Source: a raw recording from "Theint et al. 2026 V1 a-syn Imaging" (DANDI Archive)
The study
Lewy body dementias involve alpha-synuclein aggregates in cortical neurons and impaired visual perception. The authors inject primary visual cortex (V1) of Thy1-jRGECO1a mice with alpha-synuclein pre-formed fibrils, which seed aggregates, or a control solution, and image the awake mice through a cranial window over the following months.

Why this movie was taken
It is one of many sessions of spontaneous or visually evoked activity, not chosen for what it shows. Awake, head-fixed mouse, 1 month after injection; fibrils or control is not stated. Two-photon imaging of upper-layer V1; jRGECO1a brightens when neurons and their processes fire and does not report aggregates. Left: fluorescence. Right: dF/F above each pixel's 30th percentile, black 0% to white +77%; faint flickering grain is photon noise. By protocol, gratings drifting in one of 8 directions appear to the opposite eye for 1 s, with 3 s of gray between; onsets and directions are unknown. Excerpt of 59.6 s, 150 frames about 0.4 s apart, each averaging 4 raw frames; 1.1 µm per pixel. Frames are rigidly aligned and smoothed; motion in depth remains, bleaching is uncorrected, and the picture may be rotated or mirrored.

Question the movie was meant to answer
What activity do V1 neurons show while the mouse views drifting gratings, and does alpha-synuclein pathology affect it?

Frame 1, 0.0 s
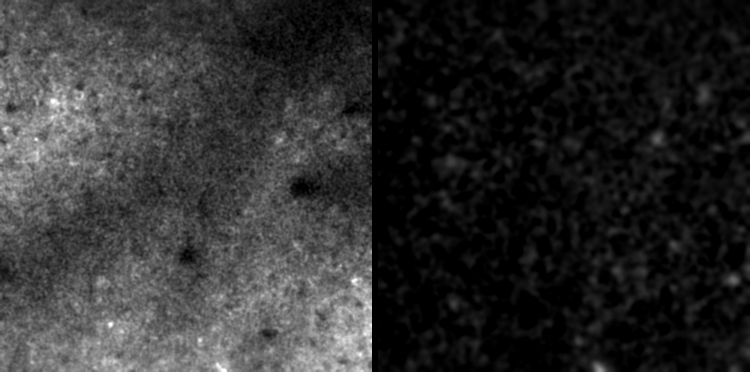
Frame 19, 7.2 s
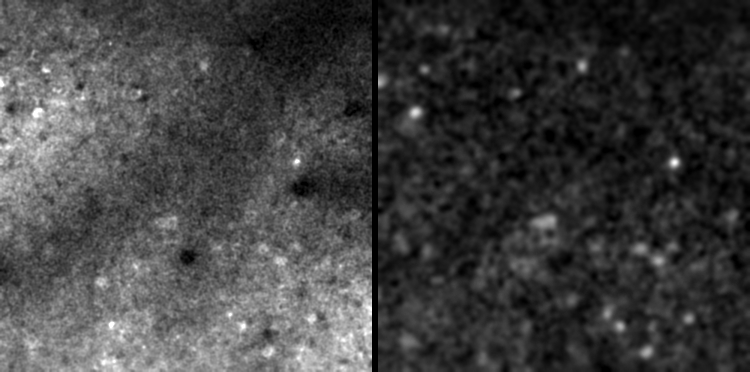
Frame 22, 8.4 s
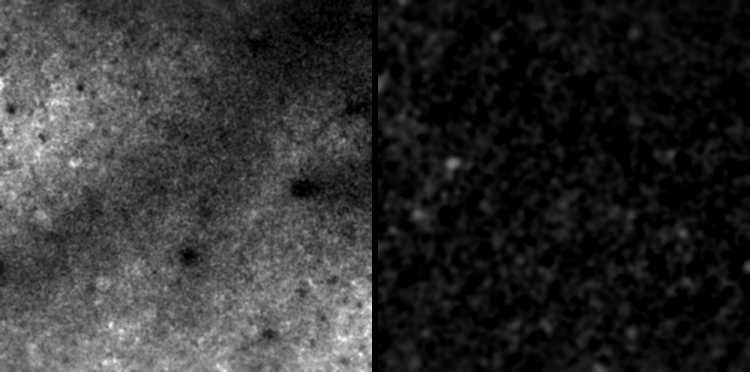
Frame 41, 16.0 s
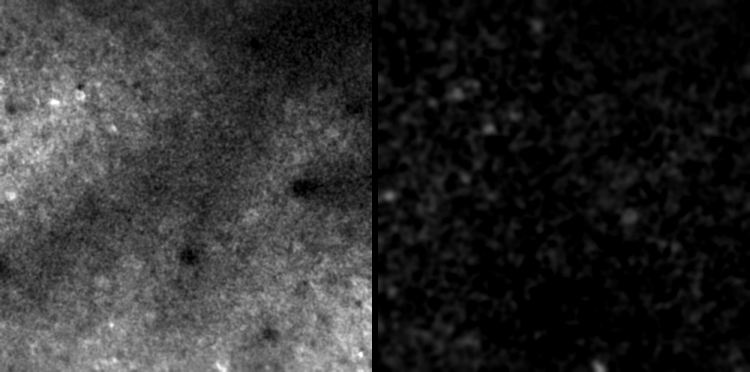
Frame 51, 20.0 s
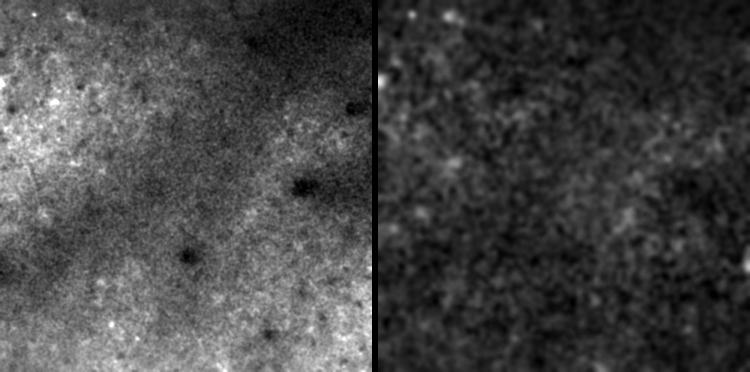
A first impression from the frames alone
One cell repeats its response pattern about 32 s apart, the length of eight 4 s stimuli. Seen: comparing close-ups, a source at the same place is also raised at 20.0 s (fading at 20.4 s) and 32.0 s, and very faintly at 0.0 s, which the notes missed. The list becomes 0 (faint), 8, 20, 32, 40, 44 and 52 s, all near a cycle step. Three pairs lie 32 s apart (0/32, 8/40, 20/52). It is not evident at 16.0, 28.0, 36.4 or 56.0 s. Inference: eight directions at 4 s each take 32 s, so a fixed direction order and a cell answering about three of them would give this. It would be a way to recover direction labels without the stimulus log. Against it: 44.0 s has no confirmed partner at 12.0 s (frame not on the sheets), the 0.0 s member is near noise, and most of these times also have strong field-wide neuropil, so neuropil contamination or coupling to population drive could produce part of the list.

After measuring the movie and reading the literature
Neural activity hints at a repeating 32-second stimulus order
In this recording a visual-cortex neuron fires at two clear pairs of moments 32 seconds apart, and the other active cells repeat as a group at the same interval, as expected if the eight moving-stripe stimuli were shown in one fixed order.

The test that would settle this, alignment to the stimulus log, cannot be run: the log is not available and the source paper could not be opened. What follows is inferred from activity.

The finding concerns one V1 neuron said to fire at matching moments 32 s apart, the time eight 4 s grating trials take. The neuron is real, and its listed events survive neuropil subtraction. But only two pairs, 8/40 and 20/52 s, are clear. The 0/32 s pair is weak. The largest response, at 44.8 s, has no partner at 12 s, and a smaller one at 22.8 s was missed. Fewer than two full rounds fit in the excerpt, and this cell alone gives p=0.04 to 0.17. It does not establish the claim.

The population does better. With field-wide brightness shifts removed, the pattern across 258 active sources resembles itself most at 32.0 s. All 7 pairs of trials eight apart are more alike than the median pair. The result stands without the target cell. A reshuffled order in each block was tested directly: among all 5040 ways of pairing first-round with second-round trials, same-slot pairing ranks first, and first also in another mouse. Both rank second at a neighbouring onset. Still, only 35 of 258 sources show a strong match individually.

The repeat is clear in 2 of 4 gratings movies, weak in one, not established in one, and absent in both spontaneous movies. So a fixed order is claimed for this recording, not for every session.

Could processing have made it? The two spontaneous movies were averaged, aligned and excerpted in the same way and show nothing. However, ten averaged frames span exactly one 4 s cycle, which makes a stimulus-locked match easier to see, and the effect is strong only after slow drift is removed: without that step p is 0.013-0.032. Depth motion was not measurable; a sharpness proxy has no 32 s peak.

The simplest cause is ordinary direction or orientation tuning under a fixed order. That tuning is untested, because no direction is known. A hint that slots three apart look alike, as in 135-degree steps, is exploratory and does not hold firmly in every movie. The silent 12 s trial may be ordinary response variability or arousal; neither was tested. Nothing bears on alpha-synuclein.

The nearest paper opened, PMC8397766, showed gratings in a fixed order by design. What remains is a practical point: stimulus slots may be recoverable from activity here, and direction would then be confounded with sequence position. This describes the protocol, not new biology.

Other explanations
Order reshuffled in each block of eight: 0.05 for this movie. For: the cell alone cannot exclude it. Against: the same-slot pairing ranks 1 of 5040. Remains open for rec_16236134 (p 0.08-0.22) and partly for rec_16236171 (p 0.0008-0.017).
Neuropil or global drive as main cause: 0.05. For: the field mean also peaks at 32 s (r 0.45), so it may add gain. Against: the cell survives annulus subtraction (correlation with field 0.26) and the population result survives mean removal.
Scanner, display or processing periodicity: 0.02. Against: 0 of 2 spontaneous movies show it under the same processing.
Spontaneous slow rhythm: 0.02. Against: slot-specific match, same period in another mouse.
Arousal or movement gain: a likely modifier that could explain 12 s failing and 44 s succeeding; untested, no behaviour in the file.
Learned expectation of the order: 0.02; untestable here without sequence changes.

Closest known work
Nearest: PMC8397766 (opened at keywords). Two-photon imaging of awake mouse V1, 12 drifting-grating directions 'presented in order', 2 s each with 4 s gray, 8 repeats. Same: a fixed repeating order with repeatable cell responses. Different: 12 directions, GCaMP6s, order known from Methods. Left as new: only that a fixed eight-slot order can be inferred from activity in this dataset without the log.
PMC6181368 (opened at keywords): Thy1-jRGECO1a V1 cells tuned to 8 directions, anesthetized, labels known.
PMC9981605 and PMC10849505 (search abstracts only): predictable sequences change V1 responses; why a fixed order could matter.
PMC8643497 (opened at keywords): cortical imaging in an alpha-synuclein model; no grating passage found.

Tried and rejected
Cell autocorrelation as proof: rejected.
Processing dependence: without a temporal high-pass, lag 8 in the main movie falls to 0.003-0.019 (p 0.013-0.032) and at one threshold is not the top lag; with a high-pass p<=0.0005 in 9 of 9 settings, but lag 8 is beaten by another lag in 1 of 9 (0.038 against 0.046). rec_16236068: p 0.009-0.048 without, <=0.0025 with. rec_16236171: p 0.33-0.61 without, 0.0015-0.21 with; lag 8 beats other lags in only 0.5 of half-cell resamples. rec_16236134: p 0.002-0.40, lag 8 usually not clearly top.
ROI-free check: 32.0 s ranks 1 in main and rec_16236068, 2 in rec_16236171, 7 in rec_16236134; 33 and 11 in the spontaneous movies. In main the value at 44 s equals it (0.047).
Onset frames were chosen after scanning all ten phases.
Folding mean activity for a period drifted to 4.24 s: uninformative.
Shared order across sessions: main and rec_16236068 match best at the predicted shift (r 0.30), but rec_16236171 does not (0.00). Not claimed.
Step-of-three structure: exploratory; after allowing for distances 1-3, p=0.001 and 0.003 in two gratings movies but 0.079 and 0.066 in the others; 0.27 at a neighbouring onset of rec_16236134; a spontaneous movie gives uncorrected p 0.06 at one phase.

